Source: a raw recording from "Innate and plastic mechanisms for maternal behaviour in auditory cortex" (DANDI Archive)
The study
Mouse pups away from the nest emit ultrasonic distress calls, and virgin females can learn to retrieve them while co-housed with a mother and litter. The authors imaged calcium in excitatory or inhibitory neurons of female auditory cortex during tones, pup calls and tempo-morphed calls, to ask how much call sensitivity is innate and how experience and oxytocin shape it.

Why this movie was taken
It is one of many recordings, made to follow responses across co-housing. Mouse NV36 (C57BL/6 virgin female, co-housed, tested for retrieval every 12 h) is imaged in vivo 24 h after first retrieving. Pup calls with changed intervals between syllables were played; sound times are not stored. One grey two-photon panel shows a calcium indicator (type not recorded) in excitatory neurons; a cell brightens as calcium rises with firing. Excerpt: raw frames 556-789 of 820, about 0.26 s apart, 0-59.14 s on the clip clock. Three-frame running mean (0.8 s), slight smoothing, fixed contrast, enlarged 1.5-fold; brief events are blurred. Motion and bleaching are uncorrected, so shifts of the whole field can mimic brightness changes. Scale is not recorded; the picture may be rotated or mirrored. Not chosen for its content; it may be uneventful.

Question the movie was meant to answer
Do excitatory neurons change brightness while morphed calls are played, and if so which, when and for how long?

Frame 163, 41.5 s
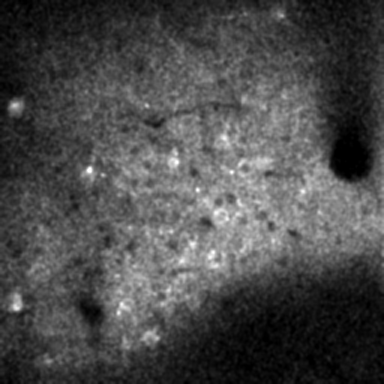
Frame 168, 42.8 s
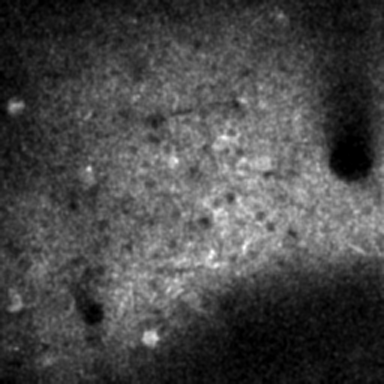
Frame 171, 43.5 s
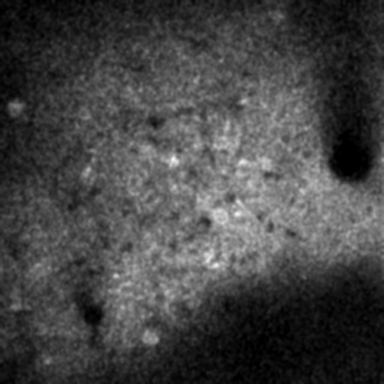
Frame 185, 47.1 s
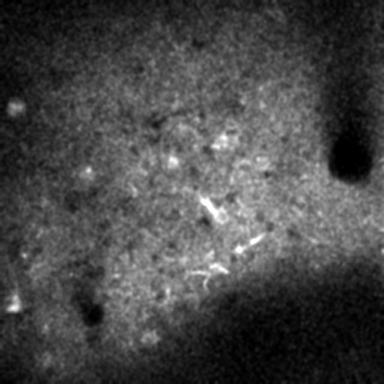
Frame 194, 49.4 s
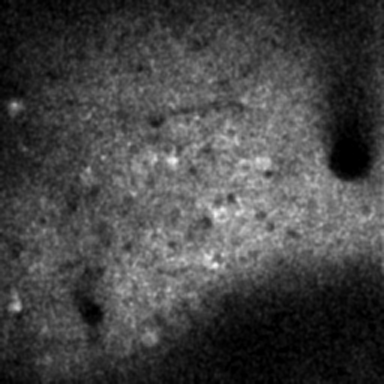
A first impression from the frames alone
Several separate neurite segments light together without any soma lighting to match. Seen: at 47.1 s a thick process beside the ring, a two-part beaded segment and a branched segment all become intense together, then fade within about 1.5 s. The ring barely brightens and no nearby soma flares. Known: apical dendrites can have large regenerative calcium events, and back-propagating spikes can invade many branches at once. Inference: these could be in-plane cuts through one arbor whose soma lies outside the plane, caught in a global dendritic event. They could also be branches of several cells driven by one input volley. It is the strongest neurite event in the excerpt, and the soma-based question would miss it.

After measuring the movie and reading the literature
Scattered dendrite pieces flash together once
In a mouse's auditory cortex, three separate bits of nerve-cell branch flashed together once while no nearby cell body flashed as strongly, most simply because they belong to one cell whose body lies outside the imaged slice, though this was not proved.

One event was seen, once, in one excerpt; its cause could not be tested. There is no z-stack, no second label and no sound times, and the control I ran on visible cells with attached dendrites in other movies gave mixed timing, so it does not set a standard.

What is seen holds. At frame 184, about 47 s, a thick process beside the ring-shaped soma, a two-part beaded piece and a branched piece near the dark edge brighten together and fade within about 1.5-2 s. Peaks are 0.45-0.92 dF/F, roughly ten times quiet noise. All three groups take part; five of six sub-segments start within 0.22 frame of each other, and a thin twig starts about half a frame later. Nothing like it recurs in 232 frames.

Processing could not have made it. A three-frame mean blurs onsets, and the fit allows for it, but it cannot create separate bright shapes. Fixed contrast clips the peaks. The excerpt hides any repeats in the rest of the recording. Lateral motion of up to four pixels does not reproduce it; a focus shift was only checked indirectly.

The soma part needs care. No nearby soma flares strongly, but the ring and two other soma-sized spots rise weakly in step, a distant soma was rising slowly, and a punctum peaks soon after. A silent soma is therefore not shown, and the parent soma may simply be out of plane.

The reading I keep, at 0.65, is one neuron's arbor cut by the plane. Synchrony and similar decay favour it; single-event correlation cannot separate it from several cells driven by one sound, which I put at 0.28. NV32 shows several cells and processes active together, which counts for that rival. A neurite at the lower left that starts later and flashes alone at frames 222-226 shows independent activity nearby. No clean soma-less group of three was found in 0 of 5 other movies' terms: none of five had one.

Arbor-wide signals in separate branches are established: r = 0.92 in L5 tufts (PMC6974354), with one structure appearing as distant regions noted as a routine analysis problem (PMC12121936), and sister branches in auditory cortex usually alike (PMC9233502). Branch failure of spike-driven calcium is also known (PMC8979587). The source text could not be opened; its record does not mention dendrites. Nothing new is left beyond one unproved example.

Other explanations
(1) Dendrites of two or more neurons driven by one volley, perhaps a call: 0.28. For: weak in-step rises at the ring and two other soma-sized spots, a punctum and another neurite within a second, and NV32 shows many processes and several somata lighting together at frames 172-180, so multi-cell events occur. Against: most of the field is silent; the lower-left neurite starts at 186.46 and flashes alone at 222-226. Not excluded.
(2) Chance coincidence of independent events: about 0.02. A random-draw test with 11 hand-listed onsets gave any triple in 0.9% of draws, but it was post hoc, including the event itself, so it is only a rough guide.
(3) Movement or frame artefact: under 0.02. Lateral movement tested and excluded. A focus shift was not tested with a second label; field mean stays 804-831 and neighbours keep their appearance.
(4) Dendrite-only regenerative event with a silent soma: 0.05, a sub-case of one arbor; untested since no parent soma is visible.
(5) The ring soma owns the process: about 0.12. The process touches it and it rises 0.10-0.12 in step, but overlap of masks can give this.

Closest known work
Nearest: PMC6974354 (opened). Same: separate dendritic branches of one neuron in one imaging plane share widespread transients (r = 0.92; 0.13 with a branch of another neuron in the example; branch-specific events under 3%). Differs: L5 tufts, visual cortex, sparse labelling, traced anatomy.
PMC12121936 (opened): says one structure can appear as 'disconnected ROIs that are far apart in the FOV', grouped by correlation; differs, clustering tested on hippocampal axons.
PMC9233502 (opened): auditory cortex L2/3 tuft branches of one cell usually act alike (0.69-0.74), occasional single-branch events; differs, anaesthetised, fear conditioning.
PMC8979587 (opened): back-propagating spikes fail to raise calcium in some L2/3 branches and such signals are hard to tell from synaptic ones in vivo; differs, mainly recordings from individual patched cells.
Left as new: nothing beyond one more unproved example, in another state of the animal.

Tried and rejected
Undoing the running mean frame by frame: too noisy, replaced by a fit. Whole-field correlation map: as many scattered patches in some time-shifted nulls. Automatic elongated-event detection: in main 38 detections against 15 with the sign reversed, group permutation p 0.73, and it missed the small beads; it gives no support. Correlation outside the event: thick-beads 0.27, about 2.5 null SDs, one of three pairs, not counted. Attached-dendrite control in other movies: inconclusive; output for the last movie (NV32) was cut off. NV32 frame 6 was too early for a difference image.

